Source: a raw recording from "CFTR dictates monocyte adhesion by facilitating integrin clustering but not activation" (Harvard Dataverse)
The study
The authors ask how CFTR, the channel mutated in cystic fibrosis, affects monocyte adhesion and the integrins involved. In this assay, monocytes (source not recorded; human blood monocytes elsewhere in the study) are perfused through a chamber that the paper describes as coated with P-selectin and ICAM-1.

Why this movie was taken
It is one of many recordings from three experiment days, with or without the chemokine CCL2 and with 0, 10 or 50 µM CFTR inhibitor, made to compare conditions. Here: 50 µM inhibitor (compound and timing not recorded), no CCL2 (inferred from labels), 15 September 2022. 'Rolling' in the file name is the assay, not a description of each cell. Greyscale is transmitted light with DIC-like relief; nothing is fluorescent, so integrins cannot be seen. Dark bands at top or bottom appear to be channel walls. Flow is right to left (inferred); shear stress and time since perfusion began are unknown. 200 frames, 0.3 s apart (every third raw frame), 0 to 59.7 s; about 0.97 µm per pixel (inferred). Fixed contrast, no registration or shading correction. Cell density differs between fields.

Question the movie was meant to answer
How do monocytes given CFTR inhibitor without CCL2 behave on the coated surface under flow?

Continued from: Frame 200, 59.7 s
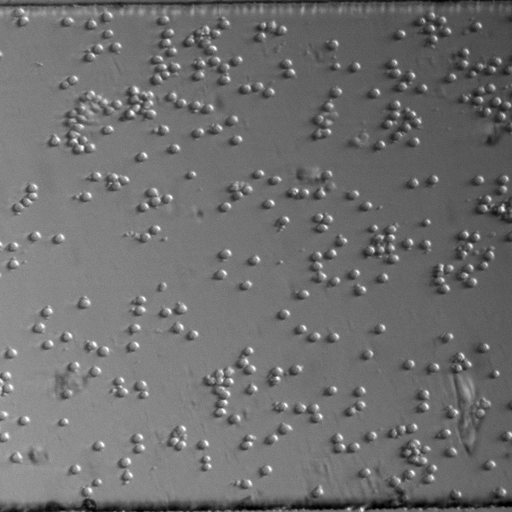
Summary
Monocytes are captured from flow and roll on a P-selectin and ICAM-1 coating, probably through PSGL-1–P-selectin bonds that break and re-form under drag. Without CCL2, LFA-1 would be expected to grip ICAM-1 only weakly, although in neutrophils P-selectin itself extends β2 integrins and ICAM-1 then slows rolling (PMC9692129), so some integrin drag is possible.

About 240 cells were at the surface at 0.0 s. Singles crept throughout at about 1–5 µm/s, with a median near 2 µm/s that stayed steady until 59.7 s. Newcomers landed repeatedly, some just downstream of slow cells (about 7, 10.2 and 34.5 s). About 340 objects were detected at the end, so arrival exceeded loss in this field.

Clusters behaved differently. From the first seconds they alternated slow creeping with jumps of roughly 40–230 µm/s, and apparently 350 µm/s once, stalling among slow monocytes, shedding strings of cells (21.9, 35.4 s) and sometimes flattening (24.9 s). Riders without their own surface bonds probably pulled away first. The core of a clump near the scar held from start to end, although a raft piled onto it and streamed off by 14.4 s. Clear spreading was never seen.

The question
The movie answers this partly. Inhibited monocytes without CCL2 attach, roll slowly and often re-tether after detaching; 0.0–5.4 s shows rolling, 5.1–5.7 and 37.5–37.8 s re-tethering, 10.2 s capture, and 59.7 s persistence. Sustained holding is uncommon: in about one in twenty 6 s track segments a cell moved slower than 0.3 µm/s. Besides the scar clump, a cell beside the mid-channel mark apparently held for the whole minute while others slid past it, though crowding at 47–49 s leaves some doubt about identity. One small round cell low in the field scarcely moved throughout, and another single held for over 30 s before creeping. These holds could reflect LFA-1, dense selectin bonds or nonspecific sticking.

In companion fields from the same day, rolling speeds overlap: medians of about 2.3 and 2.7 µm/s without inhibitor, against 2.0 and 2.8 µm/s in this and another 50 µM field. Nearly stationary segments were also scarce in all four, at about 3–10%. One field with both inhibitor and CCL2 had about 22%. With so few fields and unknown shear, these numbers show no clear inhibitor effect on rolling without CCL2 and cannot measure its effect on arrest; that needs replicates and an uninhibited CCL2 field.

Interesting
1. Clusters jump as packed units, then brake among slow cells (18.3, 36, 54 s). Cell–cell links may outlast surface tethers. The behaviour is clear, the links unknown: L-selectin–PSGL-1, or platelets bridging monocytes (perhaps some of the small knobs). Test with L-selectin or PSGL-1 blockade and CD41 staining.

2. Slow monocytes act as landing sites, but arrivals may overload their bonds: a group was driven from a few to about 25 µm/s (52.5 s), and a column failed after cells joined it (56.7 s). Yet a compact pile crept at only 4–6 µm/s from 42.3 to 49.2 s, so load alone does not decide. I am moderately confident of braking, less of overload. Vary cell density and shear, and compare landings near and away from tethered cells.

3. Holding persists at particular sites while neighbours creep. This could reflect coating patches, surface defects or a monocyte subset with LFA-1 already active; I cannot rank these. Map the coating by immunofluorescence, block LFA-1, stain for extended β2 integrin, and omit ICAM-1.

